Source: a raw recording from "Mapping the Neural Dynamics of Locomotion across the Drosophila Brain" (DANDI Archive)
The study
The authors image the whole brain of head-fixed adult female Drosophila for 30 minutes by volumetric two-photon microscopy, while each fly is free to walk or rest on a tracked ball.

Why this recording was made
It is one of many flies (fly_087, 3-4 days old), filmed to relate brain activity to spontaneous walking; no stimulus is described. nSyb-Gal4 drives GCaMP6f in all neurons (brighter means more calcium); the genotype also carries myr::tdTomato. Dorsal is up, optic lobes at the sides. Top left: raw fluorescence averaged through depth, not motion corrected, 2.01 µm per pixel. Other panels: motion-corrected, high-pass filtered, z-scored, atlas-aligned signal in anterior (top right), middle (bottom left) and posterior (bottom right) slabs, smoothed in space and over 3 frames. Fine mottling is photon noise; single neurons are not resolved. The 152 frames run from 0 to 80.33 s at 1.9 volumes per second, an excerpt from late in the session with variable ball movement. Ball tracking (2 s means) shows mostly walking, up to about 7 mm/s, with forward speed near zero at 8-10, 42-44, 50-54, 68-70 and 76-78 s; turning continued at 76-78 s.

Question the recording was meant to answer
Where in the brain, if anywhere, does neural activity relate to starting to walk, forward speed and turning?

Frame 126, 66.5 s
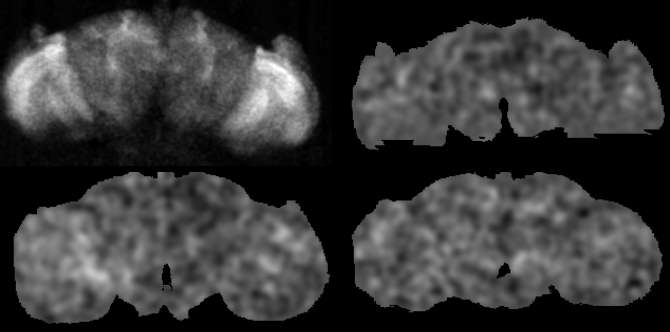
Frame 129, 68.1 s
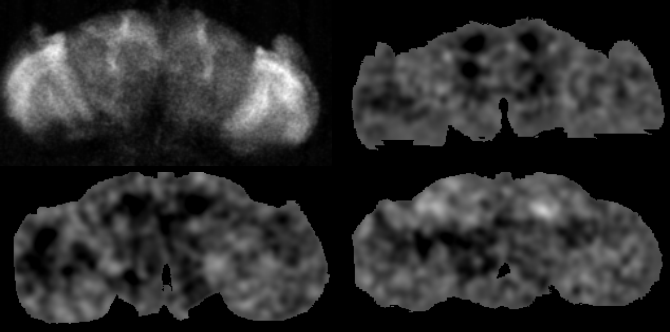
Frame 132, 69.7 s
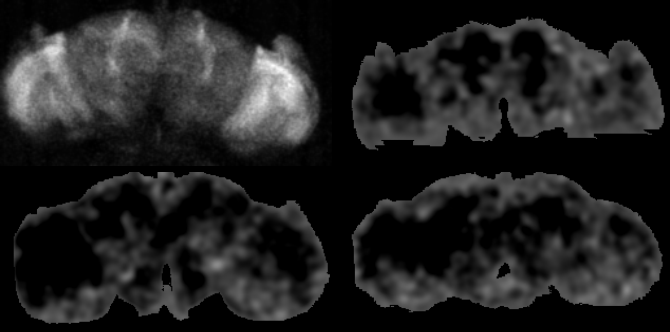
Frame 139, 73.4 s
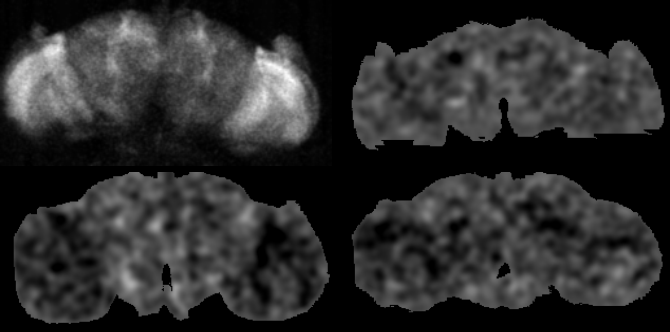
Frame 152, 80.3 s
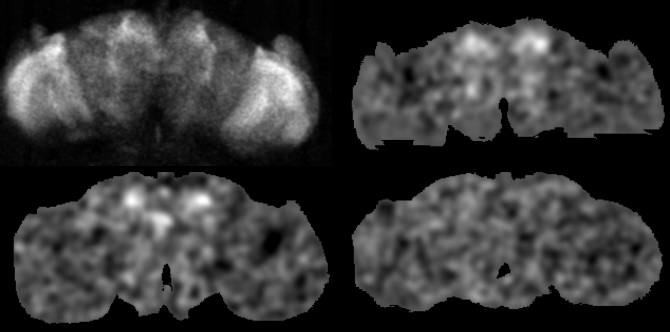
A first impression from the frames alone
The focal high and the focal low in each optic lobe are the same small structure, which changes apart from the rest of the lobe. Seen: in the less reactive lobe, the bright focus at 59.6-63.8 s and the compact low that persists at 75.5, 77.7 and 80.3 s are at nearly the same position. In the other lobe, the foci at 17-20, 31.9, 56.4-59.6 s and the isolated lows at 25.0, 28.2 and 29.8 s also share one site. At 25.0 s the focus is low while the rest of the lobe is near baseline, and at 80.3 s one focus is still low while dorsal central neuropil is high. The notes describe lobe-wide swings, so a discrete element with its own gain and lag is not explained. Inference: a specific visual neuropil, layer or modulatory projection could receive locomotor or flow-related input.

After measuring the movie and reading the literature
Optic lobe patches vary partly on their own
In this fly, one dorsal patch in each optic lobe brightens and dims more than its surroundings and partly on its own schedule; a similar effect appears in some optic lobes of other flies, but its cause is unknown.

When a fly walks, calcium rises across much of its brain, optic lobes included. The first reader saw, in each lobe, one patch that was both the brightest and the darkest spot at different times and that changed apart from the lobe. Some tests that matter could not be run: the tdTomato channel, depth motion, atlas labels, signed turning and darkness were unavailable. What follows is therefore about what is seen, not its cause.

In this fly the observation holds on both sides. Highs and lows share a site, 1.6 px apart on the left and 4.1 px on the right. At 25.0 s the left patch is low (-0.10) while its surroundings are not (+0.01); at 75.5 s left is high and right low. The right-hand lows are less striking, about the first percentile of random sites.

The reader's own refuter was that patch and lobe would be identical after scaling. With clipped frames excluded and in-plane brain shifts removed, the remainder still exceeds every comparison disk in both lobes. It is slow, unlike photon noise, and appears in at least one separate slab on each side. The raw panel shows it too, though from overlapping photons. Projection, smoothing and clipping shape the patch's size and flatten its lows but do not explain this remainder.

Across all six flies the remainder exceeds the null in 9 of 12 lobes, is demonstrably slow in 6 of 12, and reaches a separate slab in 8 of 12. Without motion removal it is 8 of 12. One fly, other6, fails most tests. The site itself recurs in 4 of 5 other flies. This is a frequent feature, not a universal one.

Much goes against a stronger reading. The patches lie in bright tissue, so part of their amplitude is signal quality. The independent share in this fly is 10% and 22% after a stringent lagged regression. Forward speed predicts the patch no better than its surround, and no separate lag is shown. Brain displacement is linked to the left-right difference in three other flies. Left and right patches dissociate strongly in only 2 of 6 flies, one with a dim right lobe.

The nearest paper I opened, Aimon et al. 2019, already describes optic-lobe components with their own time courses and medulla discharges and waves. What may be new is a fixed dorsal site with a partly independent signal. The source paper could not be read, so novelty is provisional. Neuropil, visual flow and modulation remain guesses.

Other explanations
1. High signal-to-noise site with lobe-wide gain only. For: bright location; left r2 0.62-0.79; other6 and other2 fail the slow-residual test. Against: main residuals above null, slow, and present in separate planes; foci dissociate left-right in other5 (0.28) while surrounds stay together (0.91). Explains much amplitude. 0.15 as sole cause.
2. Brain motion, including depth. For: lobe shifts explain more of the left-right difference than null in other5 (r2 0.48 vs 0.34), other3 (0.40 vs 0.26), other2 (0.40 vs 0.37); residual-motion r reaches -0.44 in other3 right; main has a 2.2 px maximum range in y. Against: main within null (0.21 vs 0.32); residual survives in-plane shift removal in 9 of 12 lobes. Z-motion and tdTomato unchecked. 0.15.
3. Visual input from ball, reflections or light to one eye: a possible source, untested.
4. Clipping, smoothing or projection: clipping flattens lows and smoothing sets patch width, but unclipped frames, raw panel and separate slabs keep the effect in main. 0.04.
5. Photon noise: rejected in main by slow autocorrelation and separate planes; not rejected in other6. 0.02.
6. Others: 0.04.

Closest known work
Nearest: PMC6395010 (Aimon et al. 2019; passages opened). Same: walking raises activity globally; optic-lobe components have their own time courses, including sudden discharges in medulla columns and large waves on the medulla, which the authors attribute to excitation light or intrinsic activity. Differs: no fixed dorsal site tracked against its lobe in passages read.
PMC10168698 (Aimon et al. 2023; passages opened). Same: global walk signal, OL and LOP components, a walk-correlated octopamine OL-PENP component, mirrored components tested for turning. Differs: the lateralised ones named are outside the optic lobe in passages read. Global walk activity was similar with painted eyes; that does not test this patch.
PMC10495430 (Schaffer et al. 2023; passages opened). Same: residual activity beyond behaviour, in small clusters, many bilateral or local. Differs: no optic-lobe focus in passages read.
PMC3810598 (passages opened): locomotor state and octopamine modulate motion neurons; single blowfly cells, no spatial focus.
Left as new, at most: the fixed dorsal site with a partly independent time course, and left-right dissociation in 2 of 6 flies.

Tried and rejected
Corrected from my first version: I said 5 of 5 flies share the site; by position it is 4 of 5 (6 of 10 lobes). I treated the raw panel as independent; it shares photons with the z panel, so I added separate-slab and autocorrelation tests.
Pure scaling: rejected as the whole story in main, kept for much of the amplitude. Distinct lag: not established. Common bilateral residual in main: not claimed (0.35, 0.15, 0.03 by method).
Left-right dissociation: main foci correlate 0.75, and 0.42 after motion removal; raw foci 0.89. In other5, z foci 0.28 but raw foci 0.73, so depth averaging or matching dilutes it; raw agrees in sign in the two opposite windows (50.6-57.5 s: L -0.011, R +0.053; 11.5-14.9 s: L +0.032, R -0.019; windows chosen after viewing). Simple left-right difference in main raw is weak on the left (max 0.23). Longest opposite runs are 6.9 s in other5 and 8.5 s in other4 but 2.7 s or less in the other four. Raw saturation negligible in the three movies checked.

